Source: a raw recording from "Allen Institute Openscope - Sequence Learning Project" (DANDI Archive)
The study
Head-fixed mice on a running wheel passively watch three 2 s greyscale natural movie clips (A, B, C) before, during and after training on the fixed sequence A-B-C, while two-photon imaging covers four visual cortical areas at two depths each. It asks whether cortical neurons come to predict a learned sequence.

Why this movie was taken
It is one of many recordings, not chosen for what it shows. Awake male mouse 690567 (Cux2-CreERT2;Camk2a-tTA;Ai93), primary visual cortex, 257 µm deep, 51 min into a training session, in the random-order part after 500 A-B-C repeats. GCaMP6f in upper-layer excitatory neurons brightens when a cell fires. Left: fluorescence. Right: dF/F against each pixel's median in this clip, 0 to +38%; flickering speckle is noise. 142 frames over 59.32 s, about 0.42 s apart, each averaging 4 raw frames; smoothed; 1.19 µm per pixel. Onsets (s): grey -1.2, B 0.8, B 2.8, A 4.8, grey 6.8, C 8.8, grey 10.8, 12.8, C 14.8, 16.8, B 18.8, A 20.8, grey 22.8, 24.8, A 26.8, grey 28.8, C 30.8, 32.8, grey 34.8, A 36.8, 38.8, grey 40.8, C 42.8, B 44.8, grey 46.8, A 48.8, 50.8, B 52.8, grey 54.8, C 56.8, A 58.8. Running (3 s means): about 50 cm/s to 12 s, 16 and 1 to 18 s, 43 and 31 to 24 s, 0 to 33 s, then 19-51.

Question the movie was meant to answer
Which cells change brightness, when, and does this relate to the clips, grey screen or running?

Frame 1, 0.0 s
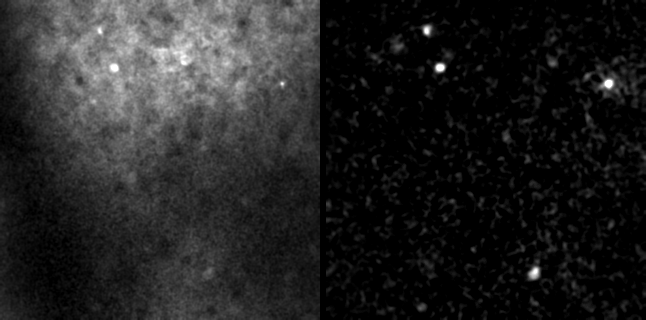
This is layer 2/3 of an awake mouse's primary visual cortex, where excitatory neurons combine thalamic and local input about the visual scene with feedback from higher areas and signals linked to running and arousal. When one of these neurons fires, calcium enters through voltage-gated channels and binds GCaMP6f, which brightens within tens to hundreds of milliseconds and fades over roughly a second, so each flash is a smeared record of recent spikes. Many upper-layer neurons are known to fire sparsely and selectively. Having seen A-B-C 500 times, the animal now gets the clips and grey in random order, which could separate responses to a clip from expectation of the next one or from running.

The mouse is running fast, with grey on screen for 1.2 s, and the population is mostly quiet. Four compact sources stand well above their medians: two neighbouring spots, one on the opposite flank and one far away in the dimmer tissue. Most are probably cell bodies, though the flank source is small enough to be a dendrite, and its faint surround may be active neuropil. They could be firing to grey or with running, or still clearing calcium from earlier spikes; one frame cannot tell. The diffuse fluorescence is mainly resting neuropil, and its uneven brightness probably reflects overlying vessels or expression, not activity.

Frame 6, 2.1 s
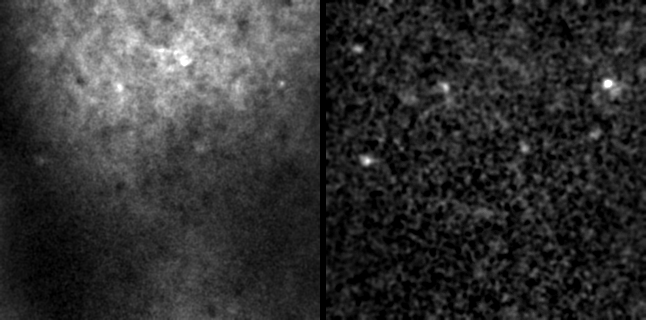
Clip B replaces grey at 0.8 s, and the active set of neurons turns over. The earlier neighbouring pair fades in turn, the upper cell by 0.8 s and the lower by 1.7 s, while the distant cell is still bright at 0.8 s but down to about a fifth of its peak by 1.3 s. The flank source roughly doubles at 0.4 s, still in grey (from about 59% to 127% above its median), so it was firing then and not just clearing calcium. It also widens to about 10 µm, which fits a cell body better than a dendrite, then declines slowly through B, perhaps with a few more spikes.

After onset, one cell at the field's edge flashes at 1.7 s and is dim again by 2.1 s. Several different neurons then light up, suggesting that different moments of the clip drive different cells. Running stays near 50 cm/s, so it is a weaker explanation than the clip, but one presentation cannot exclude spontaneous firing.

Weak signal also rises across the field, in the dimmer tissue first. By 2.1 s the rise is largest where resting indicator fluorescence is highest and follows its fine local structure, as visually driven neuropil would and stray screen light would not. In other V1 recordings, neuropil answers visual stimuli more reliably than cell bodies do (PMC5519560).

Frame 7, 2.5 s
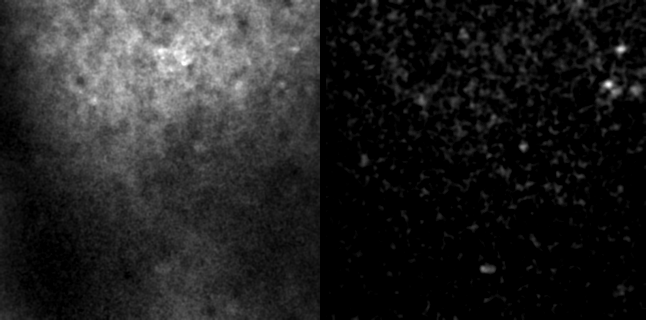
Late in clip B, with the repeat of B still 0.3 s away, the active set turns over again. The brightest neuron at 2.1 s is still well above its median but lower, and a mid-field cell also stays lit while dimming, so both are probably clearing calcium after most of their spikes. Several others fall to near background within one frame, as expected after a brief burst of few spikes. Two cells on the flank near the brightest neuron newly stand out, as does an elongated source in the dim tissue that could be a cell body or a process. This fits different neurons following different moments of the clip, though spontaneous firing remains possible.

The field-wide rise also collapses within this 0.4 s, and the dim tissue falls below its median. The tissue stays in register, and the rise had followed local indicator fluorescence, so the loss probably means that synchronous neuropil input has ended. Such a fast fall is plausible for small calcium loads, because the briefest cell flashes disappear over the same single frame.

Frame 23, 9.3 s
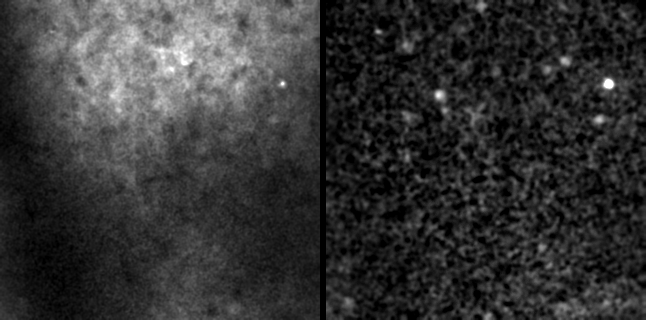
The network now gives its first evidence of following clip content: the second B presentation re-engages some neurons near the same moment. A cell on the opposite flank and a mid-field cell, both lit 1.3 s into the first B, fire again 1.4 s into the repeat (4.2 s). An edge cell lit late in the first B (2.5 s) is absent midway through the repeat (3.8 s) but very bright from 4.2 to 5.0 s, and the elongated source in the dim tissue faintly reappears at 4.6 s. The edge cell's remnant at 5.9 s, during A, probably reflects calcium clearance.

A engages few cells. Late in grey (8.4 s), the lower cell of the opening pair and the bright flank source fire again together, as they had 1.2 to 1.6 s into the previous grey. The flank source peaks at 8.8 s, just as C starts, and is already falling 0.5 s into C, so grey rather than C recruited it; several other cells then appear in C. Running stays near 50 cm/s, so it hardly explains these switches.

The field-wide signal rises mid-B again, falls late in B, stays low through A and grey, and returns with C. That repetition, in proportion to local indicator fluorescence, fits clip-locked neuropil activity.

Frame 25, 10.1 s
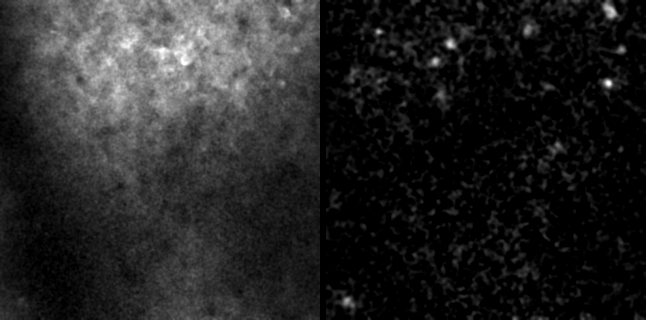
As clip C runs from 0.5 to 1.3 s, the population passes activity to a largely different set of neurons. The brightest cell is mainly clearing calcium from its burst late in grey: its raw fluorescence falls from about 74% above its median at 9.3 s to 46% at 9.7 s and 33% at 10.1 s, so no strong new burst is needed. A mid-field cell stays bright at 9.7 s, then loses its peak by 10.1 s, whereas the cell below the brightest one fades within a frame, as after fewer spikes.

By 10.1 s, two neighbouring cells and an elongated corner source stand out; a faint signal near that corner at 9.7 s suggests activity there began earlier. The cell in the far dim corner persists and brightens, so it probably fired again. Steady running explains this turnover poorly, and clip content better, though C must repeat to show it.

The field-wide signal falls while C is still playing, so it does not simply mark clip presence. It probably follows particular moments of the clip as synchronous neuropil input, since its rise scaled with local indicator fluorescence.

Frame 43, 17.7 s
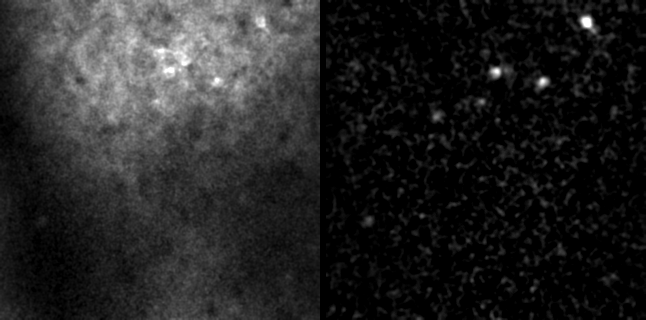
The network shifts from brief flashes to strong, repeated firing in grey. The neuron that also fired late in both earlier grey periods is intense at 11.4 s, fades to a third by 12.2 s, then fires again and stays bright from 12.6 to 14.3 s, longer than GCaMP6f decay alone should sustain. A flank cell joins it from 12.2 to 14.7 s. Both are near background 0.3 s into C (15.1 s), so grey may engage them and C suppress them, although the first returns briefly at 15.6 s. The mouse is also stopping, but the first neuron was already bright in grey during fast running, so slowing did not start it.

In C, activity passes to other neurons. A cell near the corner is intense 0.8 to 1.2 s into C (15.6 to 16.0 s), weak by 16.4 s, and intense again 0.9 s into the repeat (17.7 s), when two mid-field cells join it. That recurrence favours clip drive. The corner cell was silent in the first C, when the mouse ran at about 50 cm/s, so near-stationary behaviour could have permitted it.

A local patch of diffuse signal already grows in grey, probably active neuropil.

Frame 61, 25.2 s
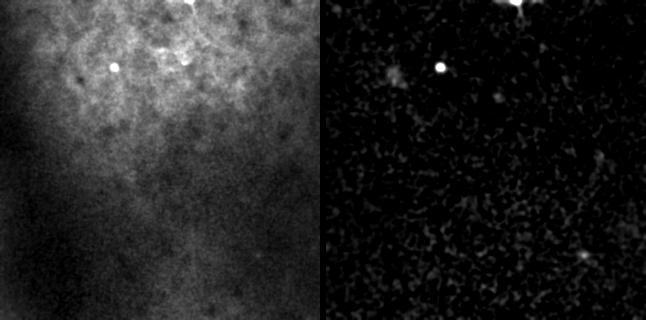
Grey again brings strong firing in a few neurons. The mid-field cell that fired in every earlier grey period is about 28% above its median 1.2 s into grey (24.0 s) and near 48% by 24.8 to 25.2 s, so it fired more. A cell at the field's edge also becomes intense by 25.2 s, its tapering extension probably a dendrite. The mouse is stopping again, but the mid-field cell also fired in grey during fast running, so slowing is not required for it.

Before that, the active set of neurons keeps changing. The brightest cells at 17.7 s have faded by 18.9 s, just as B starts. A neighbour of one, faint then, is bright from 18.5 s, peaks in B at 19.4 s and is fading at 20.2 s. A flank cell lights up 1.4 s into B, the same cell that fired 1.3 to 1.4 s into both earlier Bs, which strengthens clip drive. A engages almost none at 0.7 s, one bright cell by 1.1 s and two others by 1.9 s, so my earlier sparse A samples understated its responses.

The field-wide signal rises in B and collapses in A despite continued running, repeating the earlier pattern. That favours clip-locked neuropil over running.

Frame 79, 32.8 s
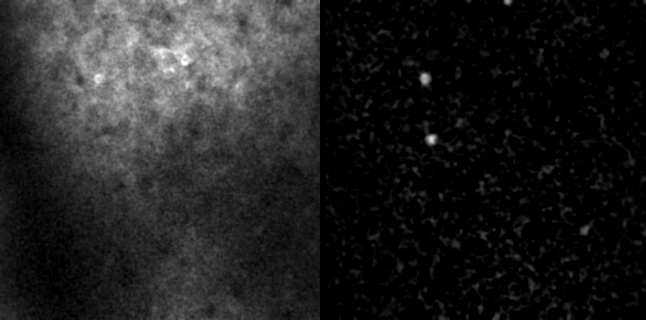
With the mouse now standing still, the network keeps switching its active neurons with the screen, so these switches do not need running changes. The two neurons intense early in grey are past their peaks by 26.5 s, while two others near the edge stand out, one of them the flank cell active when the mouse last stopped in grey. A engages few neurons 1.0 s in (27.8 s) and two clearly by 28.2 s, and grey begins nearly silent, with one small source at 29.0 s. By 30.3 s a flank neuron faint late in the previous grey fires more strongly, and the recurrent grey neuron returns only weakly. Its link to grey holds, but its strength varies.

C then recruits three intense neighbouring neurons 0.8 s in (31.6 s), and the corner cell peaks at 32.0 s. Two of the trio and the corner cell were the brightest cells 0.9 s into the C at 16.8 s, and the third was faint then. This recurrence is strong evidence for clip drive. All have faded by 32.8 s, replaced by two others, the lower already bright late in C at 32.4 s.

The field-wide signal rises and collapses within C again, now without running, which favours clip-locked neuropil over locomotion.

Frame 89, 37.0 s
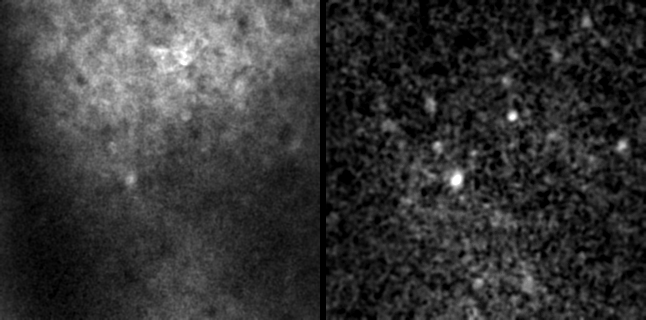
The network again follows C in its repeat, falls almost silent in grey, and reactivates just before A. Of the two neurons bright at 32.8 s, the upper is still lit at 33.7 s. The corner cell is intense at 33.7 and 34.1 s, about 0.9 to 1.3 s in, as in the three previous Cs. One of the earlier trio clearly fires again at 33.7 s, a second more weakly and the third barely, so the response recurs at reduced strength. Running resumes around 33 s, so movement or repetition could explain the reduction. Two other neurons join at 34.1 s.

Strong firing stops by 34.9 s, and only faint sources appear up to 1.4 s into grey, among them the recurrent grey neuron at 36.2 s, weaker than before. Grey alone therefore does not set its strength.

The brightest cell at 37.0 s is faint at 36.2 s but already near its peak at 36.6 s, 0.2 s before A, so A did not start it; whether it anticipates A is untestable in random order.

Diffuse signal rises in the bright tissue at 33.7 s, and field-wide 0.2 s into A (about 5% in bright and 8% in dim tissue), following local indicator structure as neuropil would. The As at 4.8 and 20.8 s, both after B, showed no comparable early rise.

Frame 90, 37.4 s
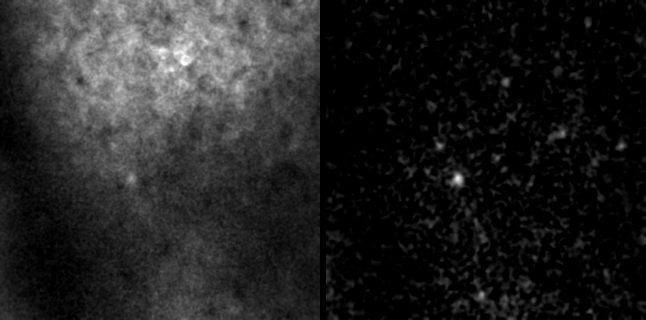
Early in A, the network winds down its opening burst of activity and recruits almost no new neurons. The brightest cell is dimmer but still well above its median at 0.6 s into the clip, so it is probably clearing calcium with few or no new spikes. The second-brightest, a compact mid-field source, disappears within this one 0.4 s step, as after a brief burst of few spikes; the tissue stays in register, so sideways movement does not explain the loss. A few weaker cells persist at lower signal, and only a faint elongated source on the flank newly stands out, too weak to call a response.

The field-wide signal collapses too, which accounts for part of each cell's apparent dimming. Because the rise had followed local indicator fluorescence, a short neuropil response early in A is the likely source, clearing about as fast as the compact cell's small calcium load.

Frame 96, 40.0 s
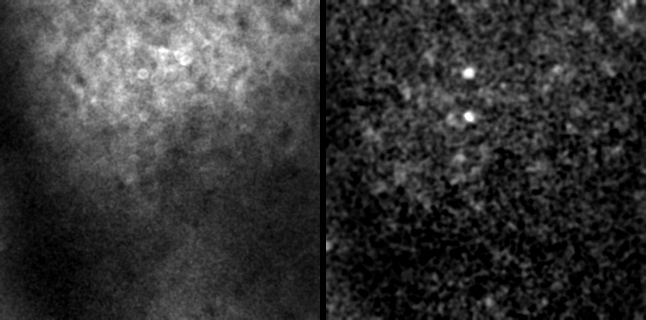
The network goes nearly silent through the middle of A, then recruits neurons late in the clip and around its repeat. The old bright cell keeps dimming through 38.3 s, consistent with calcium clearance. At 38.7 s, 1.9 s into A, an adjacent neuron is intense and two distant cells appear, again putting activity late in A. The adjacent neuron was also lit 1.9 s into the A at 20.8 s. That frame's averaging comes close to the repeat's onset, but visual latency makes late A the likelier drive.

One distant cell fades within a frame, while several others join by 39.1 s. Most fade by 39.5 s, as after brief bursts, and two different mid-field neurons are intense at 40.0 s. Few other cells match the same moments of earlier As, so selectivity for A remains weakly supported; the mouse is running.

The field-wide signal rises 0.3 s into the repeat, mainly in bright tissue, and is gone by 0.7 s. A larger rise follows at 40.0 s, about 9% in bright and 3% in dim tissue. Both scale with local indicator fluorescence, which fits neuropil activity.

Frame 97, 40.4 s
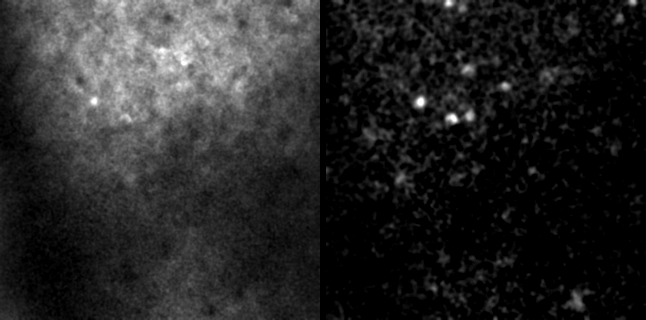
Late in the repeated A, 1.6 s in and 0.4 s before grey, the network passes activity to a new group of neurons. Of the pair intense at 40.0 s, the upper cell loses most of its signal and its bright rim in raw fluorescence, as after a brief burst, while the lower cell fades less and is probably clearing a larger calcium load. A neighbour that was only faint becomes bright with a crescent-shaped outline, as expected of a cell body whose nucleus excludes GCaMP6f. A compact cell toward the flank, not evident before, is now intense in both views, so it fired strongly within this step. Weaker sources appear at the edge and in the dim tissue.

Recruitment late in A again fits drive by clip content, though running or spontaneous firing could contribute.

Diffuse signal falls by about two-thirds, even in the bright tissue. That fits a brief neuropil response clearing about as fast as the upper cell's signal.

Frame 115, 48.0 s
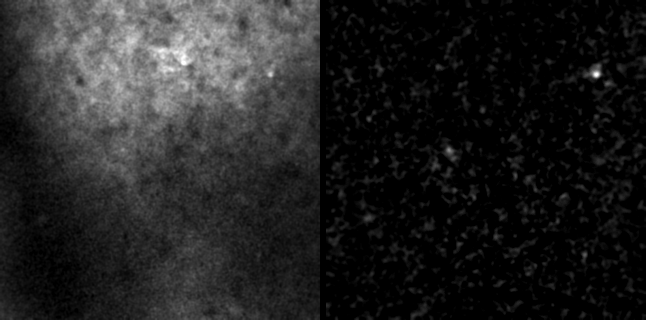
The network alternates again between near silence in grey and selective firing during clips. The late-A group has faded 0.9 s into grey (41.7 s), when the recurrent grey neuron returns weakly, and no cell is strongly active 0.1 s into C. By 43.8 s, 1.0 s into C, three neurons including an edge cell are intense; by 44.2 s, two adjacent neurons, the edge cell and an elongated source in the dim tissue are. One of the adjacent pair belongs to the trio seen 0.8 to 0.9 s into earlier Cs, and the dim source was lit 1.2 s into C at 16.0 s. The corner cell and the rest of the trio stay dark while the mouse runs at about 20 cm/s, so C drives only a partly overlapping set.

The pair is gone 0.6 s into B, while the dim source leaves a fading remnant. A cell just above the pair, faint then, peaks at 46.3 s, so it fired during B. The edge cell active late in the first two Bs fires again at 46.3 to 46.7 s. By 48.0 s, in grey, both have faded and one flank neuron is bright.

The field-wide signal is high early in B and collapses late, as before, but remains elevated later into C than in the first presentation, so its link to clip timing is loose.

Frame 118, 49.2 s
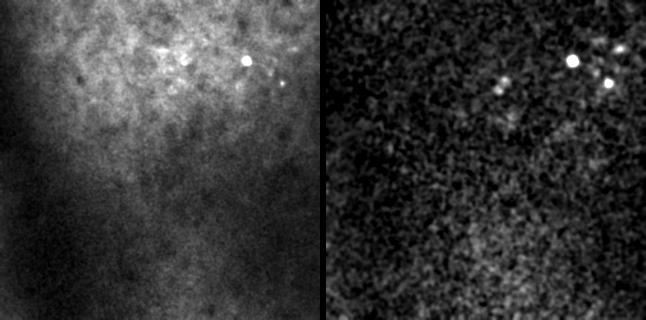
Late in grey, the network breaks its silence with a local burst, then hands activity to other neurons as A begins. The lone flank neuron brightens strongly by 48.4 s, 1.6 s into grey, together with two close neighbours, while the recurrent grey neuron across the bright tissue also fires. The lowest of the flank trio is the compact source that burst late in grey at 0.4 and 8.4 to 8.8 s; it reaches about 99% above its median, holds at 48.8 s and is down to 69% at 49.2 s. The other two fade by 48.8 s, as after brief bursts. The grey neuron is still bright at 48.8 s and gone by 49.2 s, once A is on.

A different neuron, faint at 48.8 s, becomes the brightest 0.4 s into A, joined by a weaker mid-field pair and the edge source that had fired late in B, which is therefore not exclusive to B. The brightest cell's faint start around onset resembles the earlier A, but averaging blurs the timing, so anticipation remains unproven; running could also contribute.

The field-wide signal rises around onset, about 5% in bright and 7% in dim tissue. This third early rise since the A at 36.8 s follows local indicator fluorescence, so a brief neuropil response is favoured.

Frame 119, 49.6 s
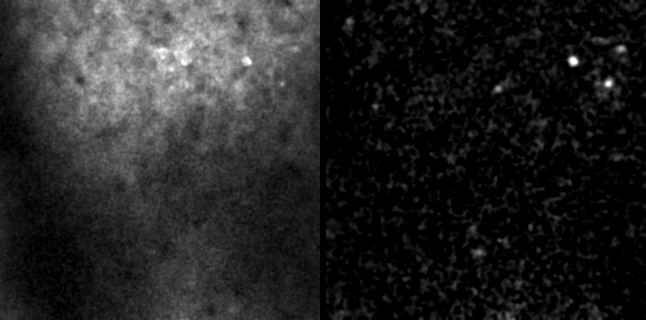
Early in A, the network again winds down its opening burst and recruits almost no new neurons. The neuron brightest at 49.2 s has dropped in both views but still leads the field 0.8 s into the clip, so it is probably clearing calcium with few or no new spikes. The compact flank source left from grey also declines but stays bright 1.2 s after its burst, which fits slow clearance of a large load, perhaps with a few added spikes. The edge source weakens, and only the lower of the mid-field pair remains faintly visible. A weak source stands out in the dim tissue, but the lost background may simply have unmasked it.

The field-wide signal disappears within this 0.4 s, as it did between about 0.3 and 0.7 s into the two previous A clips. Because it had followed local indicator fluorescence, it was probably a short, small neuropil response that cleared sooner than the larger calcium loads of the bright cells.

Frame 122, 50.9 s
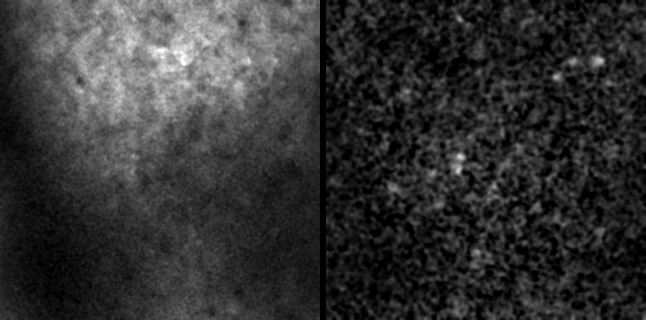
The network goes almost quiet in mid-A, then recruits a few neurons weakly late in the clip and around its repeat. The neuron brightest at 49.6 s drops to a faint spot within one 0.4 s step, in both views, consistent with GCaMP6f clearing calcium after spiking stopped. The compact flank source fades more gradually and is still faintly visible at 50.5 s. By then, 1.7 s into A, an edge source faint at 50.1 s has strengthened and a mid-field one appears.

At 50.9 s these give way to others: two touching spots, possibly neighbouring cells, near the border of the dim tissue, and a weak cluster around the old bright neuron. Their spikes probably began late in A, since the repeat is only 0.1 s old. All are much weaker than the late-A responses near 39 and 40 s, so any clip drive varies between repeats.

The field-wide signal jumps as A restarts, the fourth such rise since 36.8 s. Each frame averages about 0.4 s and can include an early visual response, and the rise again follows local indicator fluorescence, which favours neuropil. Part of each source's apparent gain is this background.

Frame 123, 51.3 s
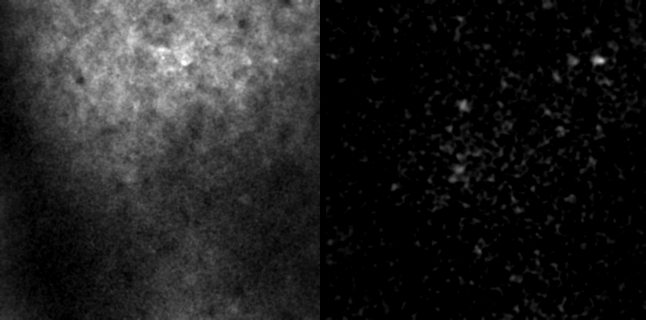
Half a second into the repeated A, the network stays sparse and its few active neurons split into those going quiet and those still firing. Of the touching pair near the dim tissue, the upper source has almost vanished while the lower remains faintly, consistent with clearance after few spikes. In the cluster near the old bright neuron, one source disappears and another weakens. The brightest stays prominent although the background beneath it has gone, so it probably fired again. One mid-field source, not evident at 50.9 s, now appears weakly above the pair; because the background fell, this modest rise is probably real activity, but it is too small to call a response to A.

The field-wide signal collapses again. The last four A clips, from 36.8 s on, all show an early rise lost by 0.5 to 0.8 s, which fits a brief, clip-locked neuropil response; earlier As showed it weakly or not at all, so context or behavioural state may change it.

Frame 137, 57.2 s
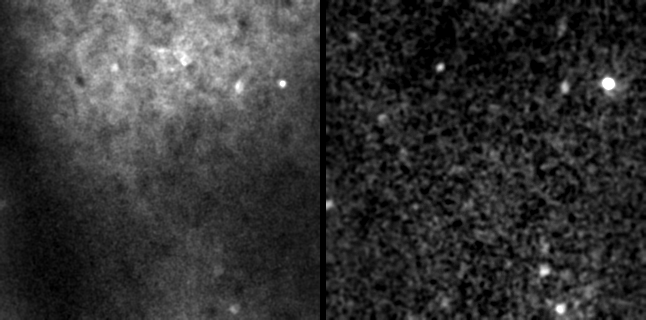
The network goes from sparse firing late in A to broader recruitment in B, near silence early in grey, then strong firing in two grey-linked neurons. One bright and two weak sources at 52.2 s are replaced 0.6 s into B by a cell at the tissue's edge, which stays bright past 54.3 s, so it kept firing. Others join 1.5 s into B, including the flank cell that fired 1.3 to 1.4 s into the first three Bs and a mid-field cell seen then in the first two. Only remnants of this group remain 0.3 s into grey.

The recurrent grey neuron is intense from 55.5 s, 0.7 s into grey, and the compact flank source joins at 56.0 s, reaching about 136% above its median by 56.8 s. By 57.2 s, 0.4 s into C, the grey neuron has lost nearly half its signal and the flank source, though at the dF/F display's ceiling, has begun to fall in raw fluorescence, so both fired mainly before C. An elongated neighbour, also lit 0.3 s into C at 15.1 and 31.1 s, is probably driven by C; two dim-tissue cells are newly bright too.

The field-wide signal is high in B, lost in grey and back early in C, again scaling with local indicator fluorescence, which favours clip-locked neuropil.

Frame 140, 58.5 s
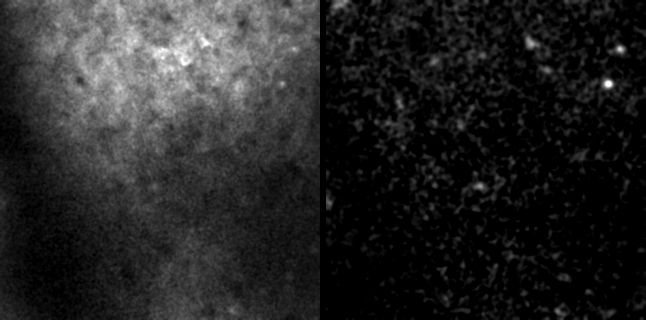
As C plays from 0.4 to 1.7 s, the network lets its carry-over from grey fade and passes activity through small, changing groups of neurons. The compact flank source, at the display ceiling in dF/F until 58.1 s, loses raw fluorescence at each step (about 117, 101, 78 and 39% above its median), so it is mainly clearing a large calcium load, though its slow fall allows some added spikes.

Its elongated neighbour vanishes by 0.8 s and the dim-tissue cells weaken, as after few spikes, while another dim-tissue source appears and soon fades. At 1.3 s a neuron in the bright tissue fires strongly, showing an angular cell outline, then dims within a frame. A small flank source and weaker mid-field ones follow at 1.7 s.

The trio and corner cell that fired 0.8 to 1.3 s into C between 15 and 34 s stay dark now that the mouse runs at about 50 cm/s, as they did in the first C at that speed. Their response to C therefore seems to depend on behavioural state, though time could also matter.

The field-wide signal falls in dim tissue by 0.8 s but stays about 2% up in bright tissue, lower than in the C at 44.2 s, so neuropil follows clip timing only loosely.

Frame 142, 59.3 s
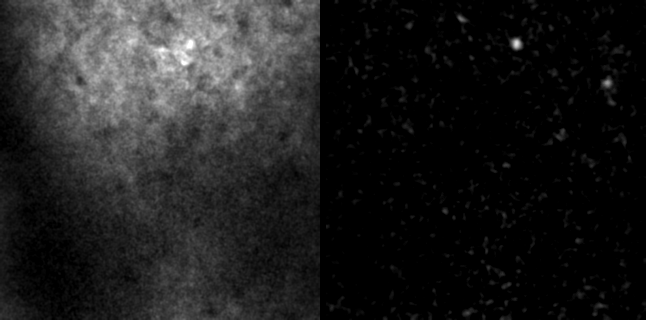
At the C-to-A switch, the network hands activity from late-C neurons to one strongly firing cell. The angular neuron and small flank source fade by 58.9 s. A compact source at the far edge of the bright tissue flashes then, only 0.1 s into A, so its spikes probably began in late C. By 59.3 s it is only a faint remnant, as after a brief burst. The large-load flank cell keeps dimming, consistent with calcium clearance.

Half a second into A, a round neuron beside the angular one is intense in both views. It showed no clear signal at 58.9 s, so it fired within this step. Unlike the two earlier A-onset cells with faint precursors, its timing needs no anticipation and fits a visual response, though one event cannot exclude spontaneous firing or running.

At onset the diffuse signal rises only slightly, in dim tissue, and it falls below its median everywhere by 0.5 s. This is a weak version of the early rise in the previous four As, which probably reflected brief neuropil activity.

